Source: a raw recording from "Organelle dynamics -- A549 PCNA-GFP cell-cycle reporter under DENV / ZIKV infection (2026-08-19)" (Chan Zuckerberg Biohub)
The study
Live A549 human lung adenocarcinoma cells, endogenously tagged with PCNA-GFP, were left uninfected or infected with Dengue or Zika virus at MOI 5 (70,000 cells seeded per well) and imaged in 3D on the mantis correlative label-free and light-sheet microscope. The collection holds 25 fields from one well per condition.

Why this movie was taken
It is one field of the uninfected control, well B2. No virus was added to it, and no channel reports infection. Left panel: PCNA fluorescence (white), a reporter of DNA replication foci in S phase. Right panel: label-free phase of the same field, one plane. There are 67 frames, 30 min apart, from 5 h to 38 h after the other wells of the plate were infected; 0.227 µm per pixel. Fluorescence is a projection that may not span the cells' whole depth, shown with gamma 0.55 and fixed contrast, so the brightest parts can saturate. Bleaching, drift and focus are uncorrected. Fields of one well can overlap and are not independent replicates. The field was not chosen for what it shows and may be uneventful.

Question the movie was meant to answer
How do PCNA signal and cell appearance behave over time in uninfected cells, as a reference for the infected wells?

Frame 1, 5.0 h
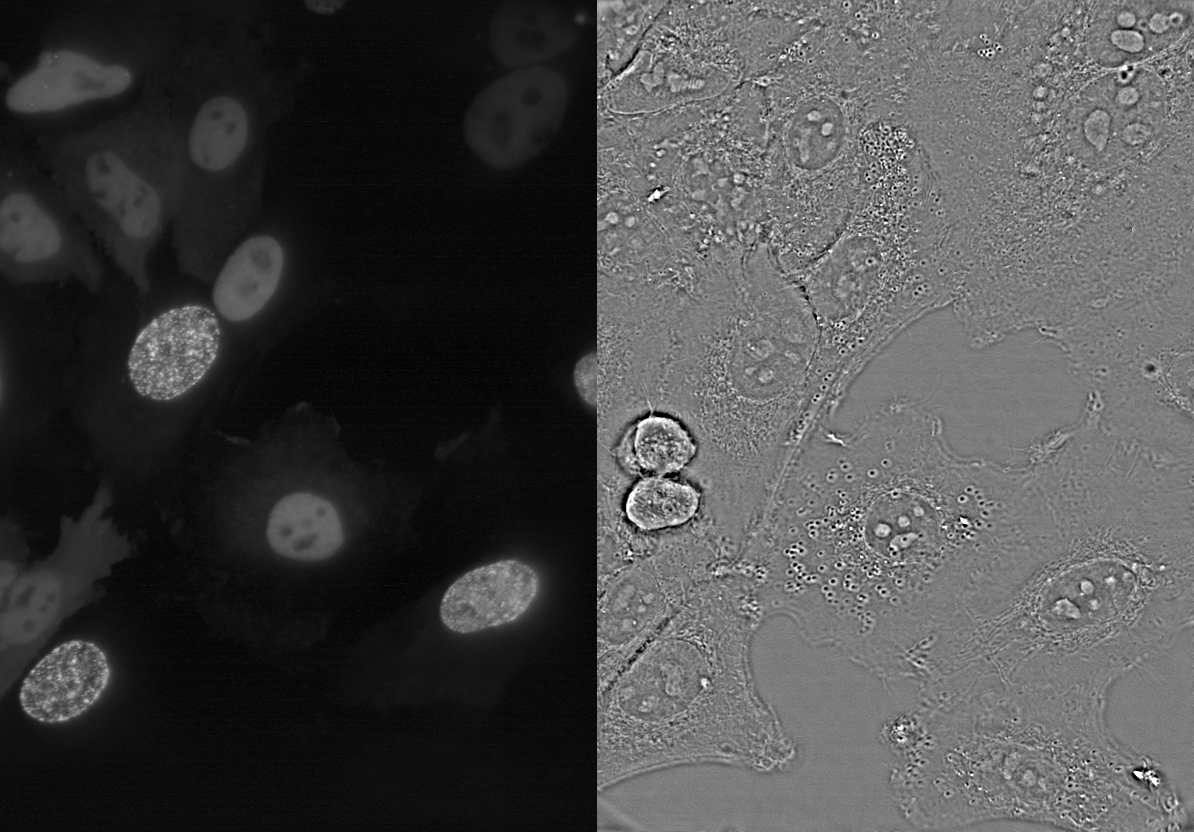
These are A549 lung carcinoma cells cycling without virus. PCNA is the sliding clamp that encircles DNA and tethers polymerases. In S phase it gathers at replication sites as foci that change from many fine points to fewer, larger clusters late in S. Outside S phase it is mostly diffuse in the nucleoplasm and excluded from nucleoli, and after nuclear envelope breakdown it spreads through the mitotic cell. This well sets the normal timing and appearance against which Dengue or Zika effects can be judged.

The population is asynchronous. Three nuclei in full view are replicating. Two carry distinct foci through the nucleus and along its rim, which suggests mid S or later, with the lower-left one the coarsest; the lower-right one has the finest foci and is probably earlier. Most others hold smooth PCNA around dark nucleoli, so they are in G1, G2 or quiescence, which one frame cannot separate. The bright upper-left nucleus is smooth except for a few pinpoint foci, so it has probably only just finished S. Two large nuclei near the upper edge are dim, and one spread cell near the bottom has a clear nucleus in phase but almost no PCNA; low PCNA in non-cycling cells is one possibility, limited projection depth another.

The cells are flat and adherent, with open substrate still available for spreading. One non-replicating cell carries many refractile perinuclear droplets, probably lipid, so such granules exist without infection. Two rounded cells lie together with no clear PCNA signal; they could be dying, loosely attached or recently divided.

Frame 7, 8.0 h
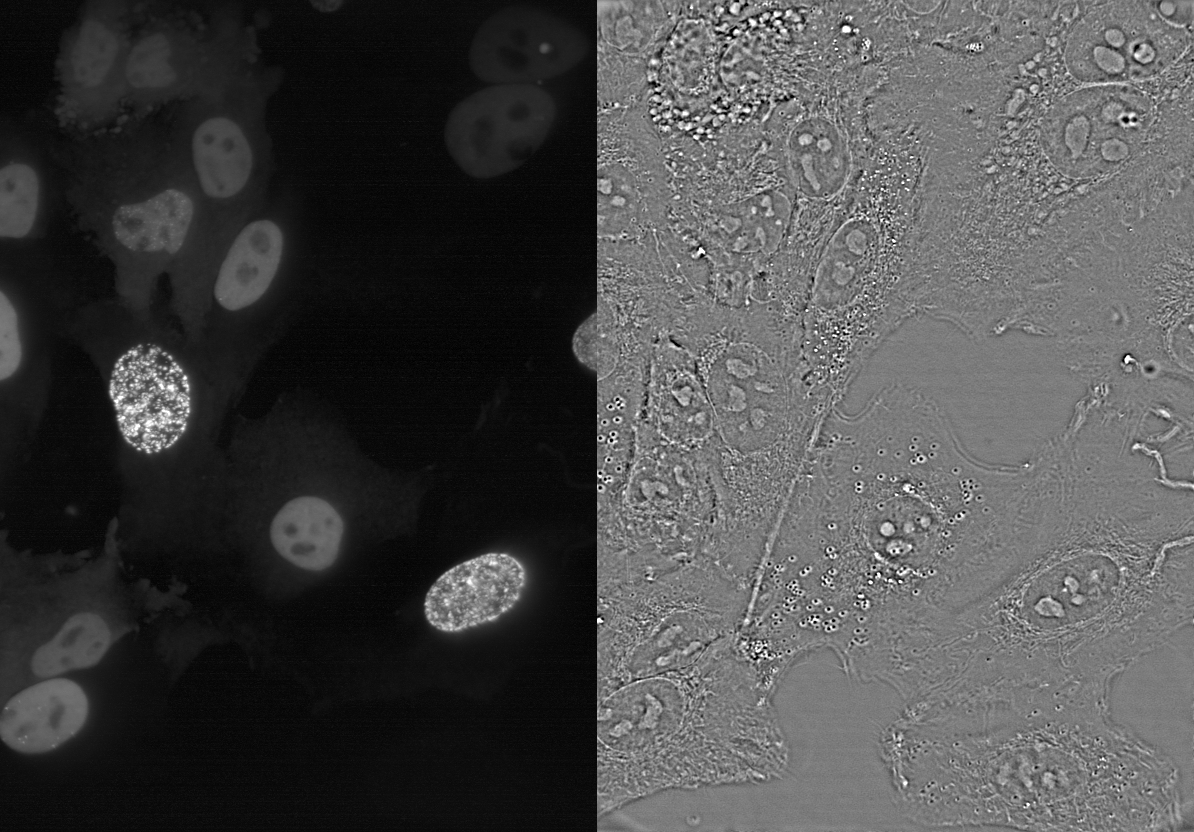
The cells advance through every part of the cycle here. The lower-left nucleus finishes S phase: its PCNA foci merge into fewer, larger clusters by 6.5 h, as late-replicating heterochromatin is copied, then the clamps unload and by 7.0 h PCNA is nearly smooth, the start of G2. A nucleus at the left edge makes the same exit by about 7.5 h. Two other replicating nuclei brighten with more prominent foci, while an indented, previously smooth nucleus in the upper left turns mottled at 8.0 h, probably entering S from G1.

The bright, smooth nucleus at upper left was in G2: its last pinpoint foci are gone after 5.0 h, its cell rounds and PCNA spreads through it by 6.5 h, after envelope breakdown. That makes its G2 no longer than about 2 h if those foci marked the end of S. It divides by 7.0 h, and two dim daughter nuclei have re-formed by 8.0 h.

The two rounded cells flatten into a pair with clear nuclei, so they were almost certainly newborn daughters, not dying. They remain PCNA-dark despite that division, which suggests some cells lack the tag rather than being non-cycling.

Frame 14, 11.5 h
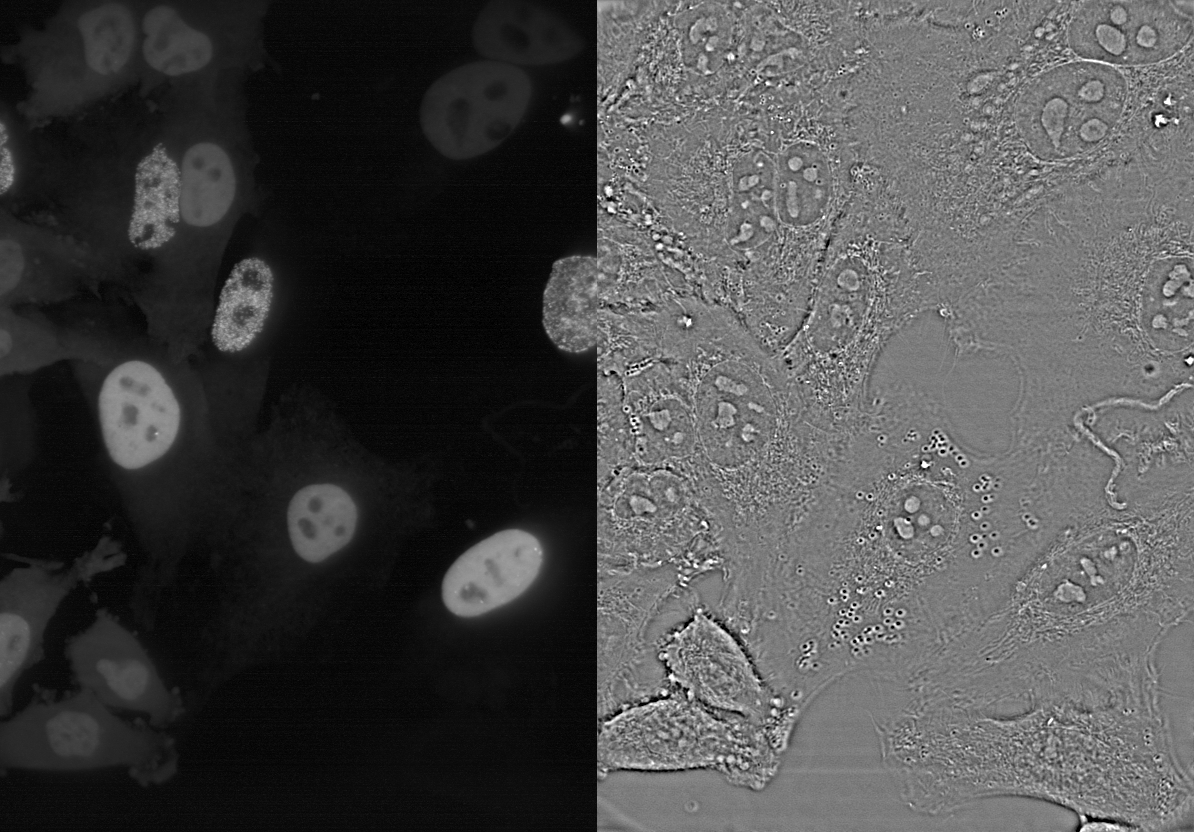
Two cells now complete genome replication. In the left-centre nucleus, the PCNA foci coarsen until, at 10.0 h, only sparse bright clusters remain, mostly at the nuclear rim, where late-replicating heterochromatin commonly lies. By 10.5 h nearly all the clamps have unloaded. The lower-right nucleus follows, going from large clusters at 11.0 h to smooth at 11.5 h, so the end of S is abrupt.

The lower-left cell that finished S near 7.0 h loses its nuclear boundary by 10.5 h, rounds by 11.0 h and has two daughters by 11.5 h, giving a G2 of roughly 3–3.5 h. The left-edge cell that finished S around 7.5 h probably divided on a similar schedule, leaving two dim nuclei.

Other cells enter S: the elongated nucleus below the upper-left pair gains fine foci by 9.0 h, and a left-edge nucleus by 10.0 h. The droplet-bearing cell stays smooth. The PCNA-dark bottom cell loses its distinct nucleus and nucleoli in phase at 11.5 h, possibly entering mitosis, though focus could also explain this.

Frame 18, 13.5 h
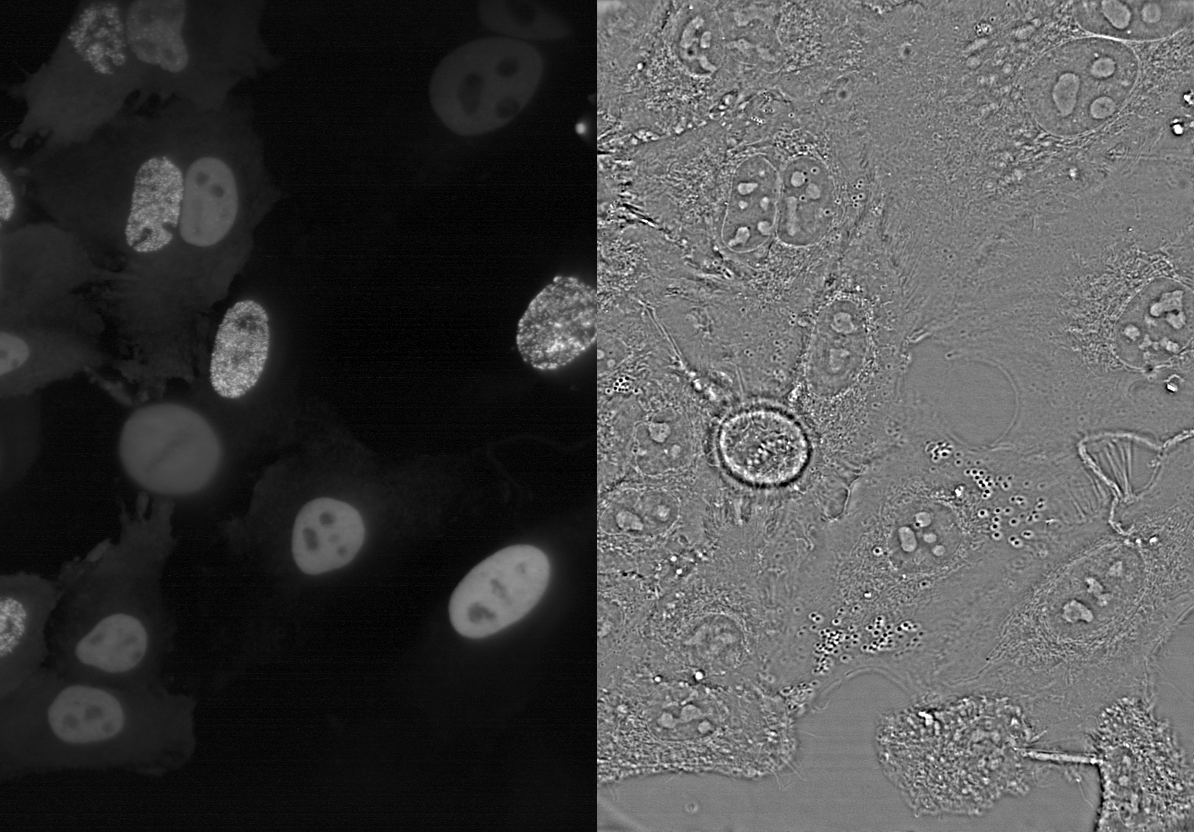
The left-centre cell completes G2 and enters mitosis. It unloaded its clamps near 10.5 h, and at 13.0 h its PCNA turns mottled while the nucleoli fade, as expected when condensing chromatin excludes PCNA in prophase. By 13.5 h the cell is round, with PCNA throughout except a dark central bar, the metaphase plate. G2 lasted about 2.5–3 h, close to the earlier example. The lower-right nucleus loses its last foci by 12.0 h and stays smooth, in G2.

The PCNA-dark bottom cell was indeed entering mitosis: it rounds on retraction fibres at 12.0 h, and its two daughters flatten by 12.5 h, joined by a thin bridge at 13.5 h. Division with almost no PCNA signal again favours a missing or weak tag.

The lower-left daughters spread as their nuclei enlarge and nucleoli re-form, consistent with early G1. One nucleus of the top-left pair gains foci from 12.5 h; if these are the 8.0 h daughters, G1 was only about 5 h. Foci in the right-edge nucleus coarsen as S advances.

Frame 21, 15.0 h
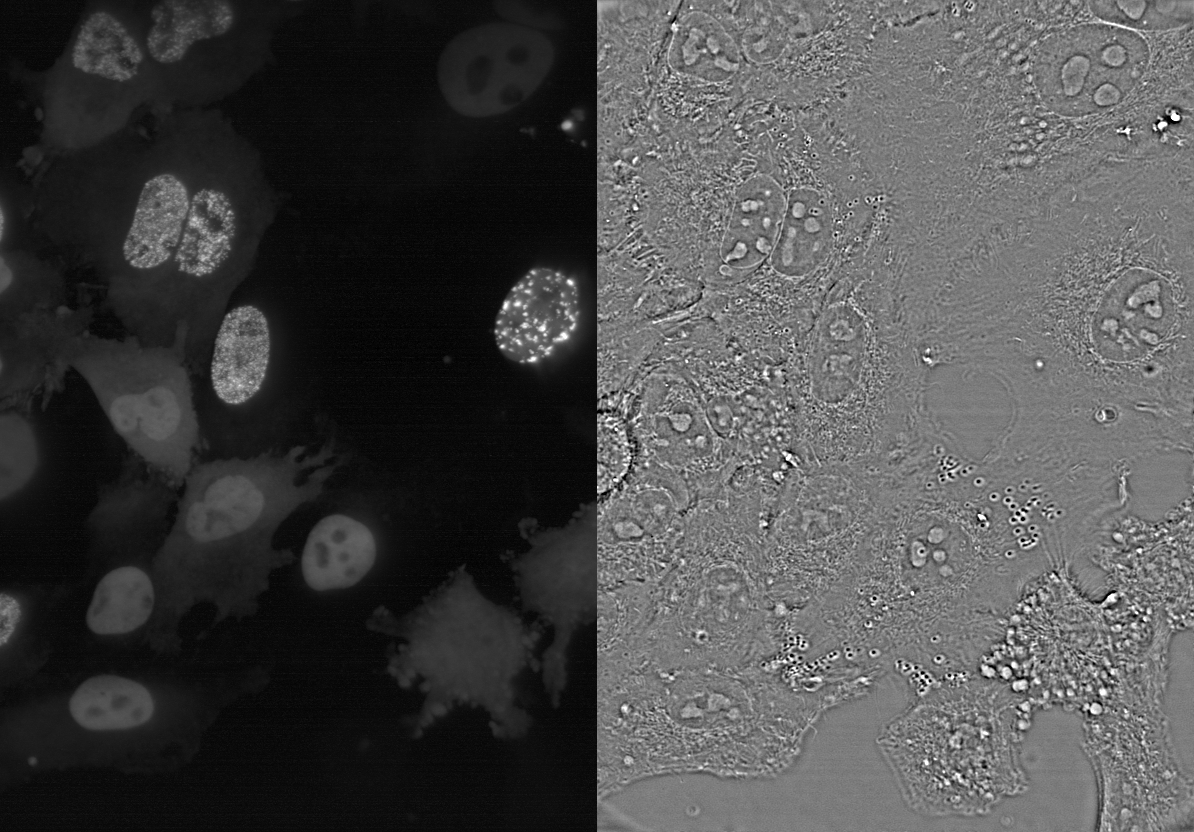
Two neighbouring cells move through mitosis about an hour apart. The left-centre cell leaves metaphase and by 14.0 h has become two blebbing daughters, as the cortex contracts and cytokinesis ends. By 14.5 h they spread and PCNA concentrates in reforming nuclei, and by 15.0 h those nuclei show dark nucleolar gaps. Their cytoplasm still holds PCNA, so nuclear import is probably incomplete.

The lower-right cell leaves G2 abruptly: its bright, smooth nucleus is gone by 14.0 h and PCNA fills a cell pulling in on retraction fibres. It rounds further at 14.5 h and by 15.0 h appears as two blebbing halves without visible nuclei. Its G2 lasted about 2–2.5 h, like the others. A cell at the left edge has also rounded, probably in mitosis.

The right-hand nucleus of the touching upper-left pair enters S, with foci clear by 14.5 h, while its partner was already replicating. The right-edge nucleus reaches late S, its foci now few and bright. The PCNA-dark daughters' bridge disappears by 14.5 h, consistent with abscission.

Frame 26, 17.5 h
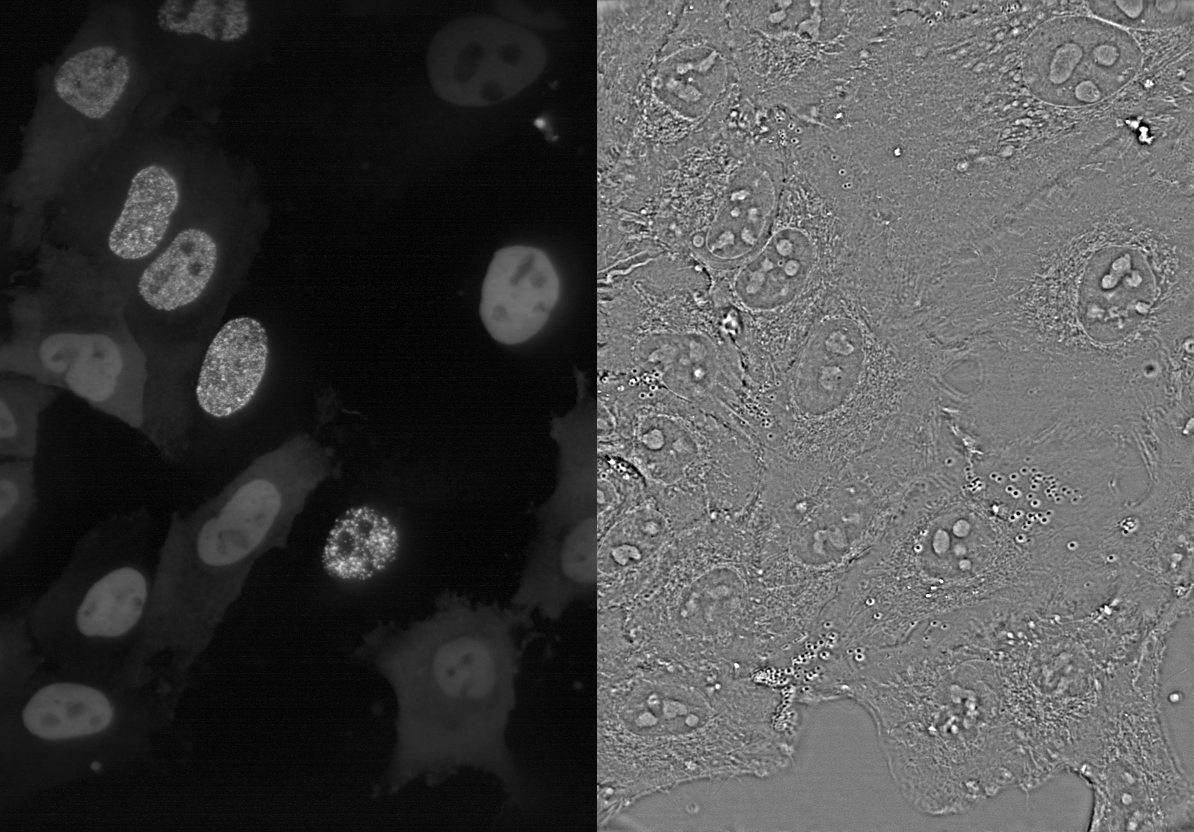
The droplet-bearing cell apparently starts S phase. Its PCNA stays smooth through 16.5 h, faint foci appear at 17.0 h, and by 17.5 h bright foci fill the nucleus around its nucleoli as the soluble pool dims, so clamps have moved onto chromatin within about an hour. At least 11.5 h of smooth PCNA beforehand then means a long G1 or quiescence, not G2. The foci are coarser than in its mid-S neighbours, but the indented nucleus, the oval nucleus and the right-hand member of the touching pair all began S with the same sparse, bright foci before these became finer and denser. This is therefore the ordinary onset of S here, probably the first clusters of early origins, and PCNA recruitment to DNA damage is unlikely.

The right-edge nucleus does the opposite: its large late-S clusters are almost all gone by 15.5 h and the last spots by 16.0 h, as it enters G2. The oval nucleus below the upper-left pair, replicating since about 9.0 h, still holds foci, now more distinct, so its S phase exceeds 8 h.

The lower-right daughters re-form dim nuclei from 15.5 h and flatten, and the rounded left-edge cell has been replaced by two nuclei, probably its daughters. The left-centre daughters remain smooth, consistent with G1.

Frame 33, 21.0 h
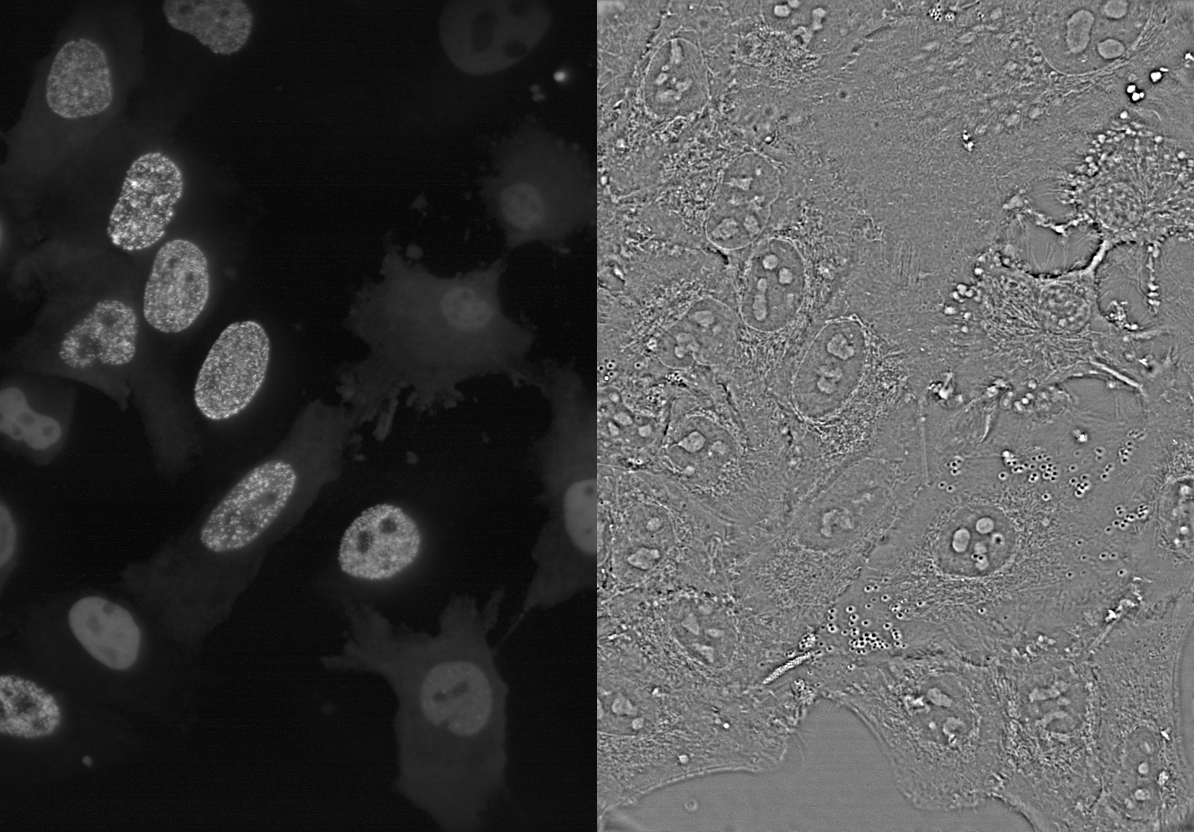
The right-edge cell completes G2 and divides. It finished S by 16.0 h and keeps a smooth nucleus through 19.5 h. By 20.0 h its envelope has broken down and PCNA fills a cell retracting on long fibres. It is compact at 20.5 h, and by 21.0 h two daughters are spreading with dim, re-forming nuclei. This G2 lasted about 4 h, and division about 1 h.

Three cells leave G1 for S almost together: the elongated left-centre cell, the lobed nucleus left of the oval one and the lower-left nucleus, all with foci emerging around 20.0 h and clear by 20.5 h. The elongated and lobed cells are the two daughters of the 14.0 h division, so these sisters had the same G1 of about 6 h. The lower-left nucleus is a daughter of the 11.5 h division, with a G1 of about 8.5 h, and its sister is still smooth.

The upper member of the touching pair gains larger clusters, suggesting later S, while the oval nucleus is still replicating after about 12 h. The droplet-bearing nucleus enlarges and its foci become finer and denser, favouring sustained replication over transient damage repair.

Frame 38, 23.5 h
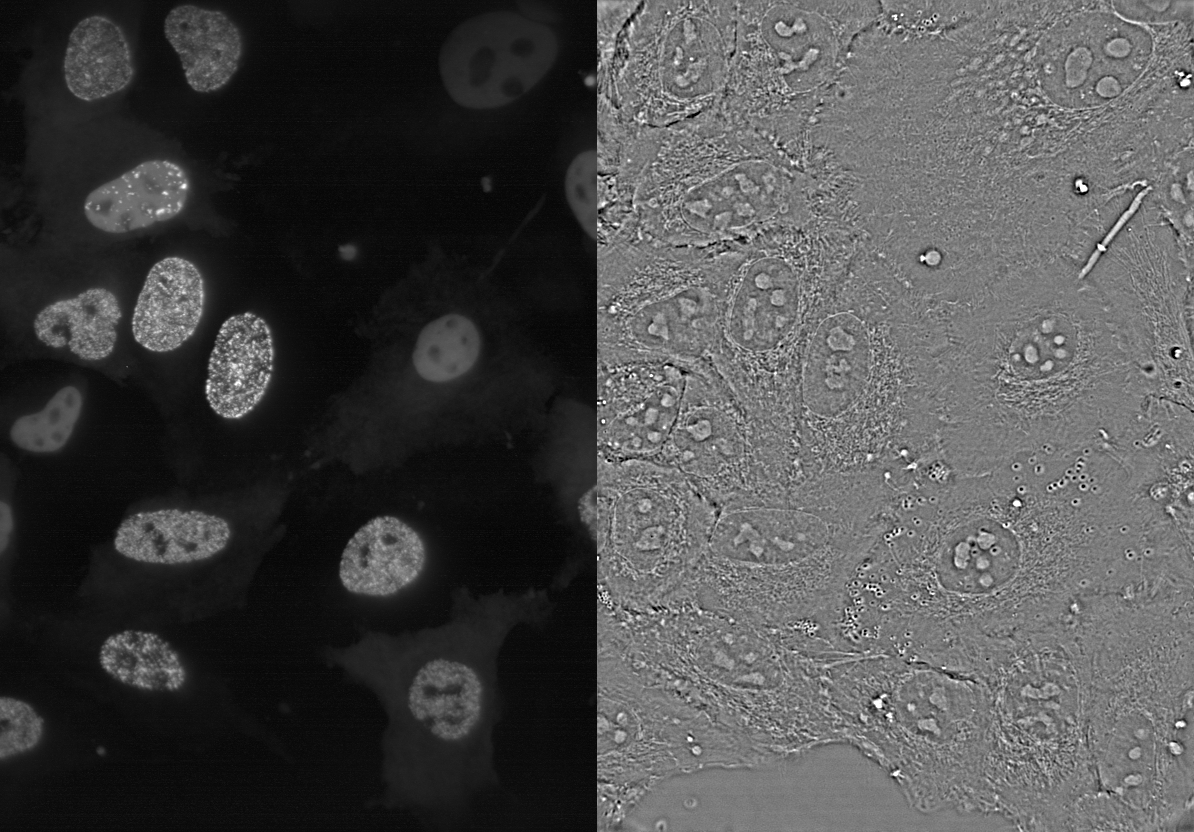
The upper cell of the touching pair finishes copying its genome. Its PCNA foci fuse into large, bright clusters by 22.5–23.0 h. Within the next 30 min nearly all of that PCNA returns to the diffuse pool, leaving a few spots mostly near the nuclear rim where the last heterochromatin is probably being copied. This is the indented nucleus that began S at 8.0–8.5 h, so its S phase lasted about 15 h. In other human lines followed with a PCNA reporter, S averages 7.6–10.1 h (PMC6423720). The oval nucleus, replicating for over 14 h, now has sharper, larger foci, so it is advancing through S slowly rather than stalling.

Two other cells begin S. The lower-right cell gains foci by 21.5–22.0 h; if it is a 15.0 h daughter, its G1 was about 6–7 h. The remaining lower-left daughter of the 11.5 h division stays smooth until about 23.0 h and has clear foci at 23.5 h, a G1 of nearly 12 h. Its sister began S at about 20.0 h, so G1 length can differ by some 3 h even between sisters.

The 21.0 h daughters flatten by 21.5–22.0 h; the left one rebuilds a larger nucleus with discrete nucleoli and rising PCNA, as expected in early G1.

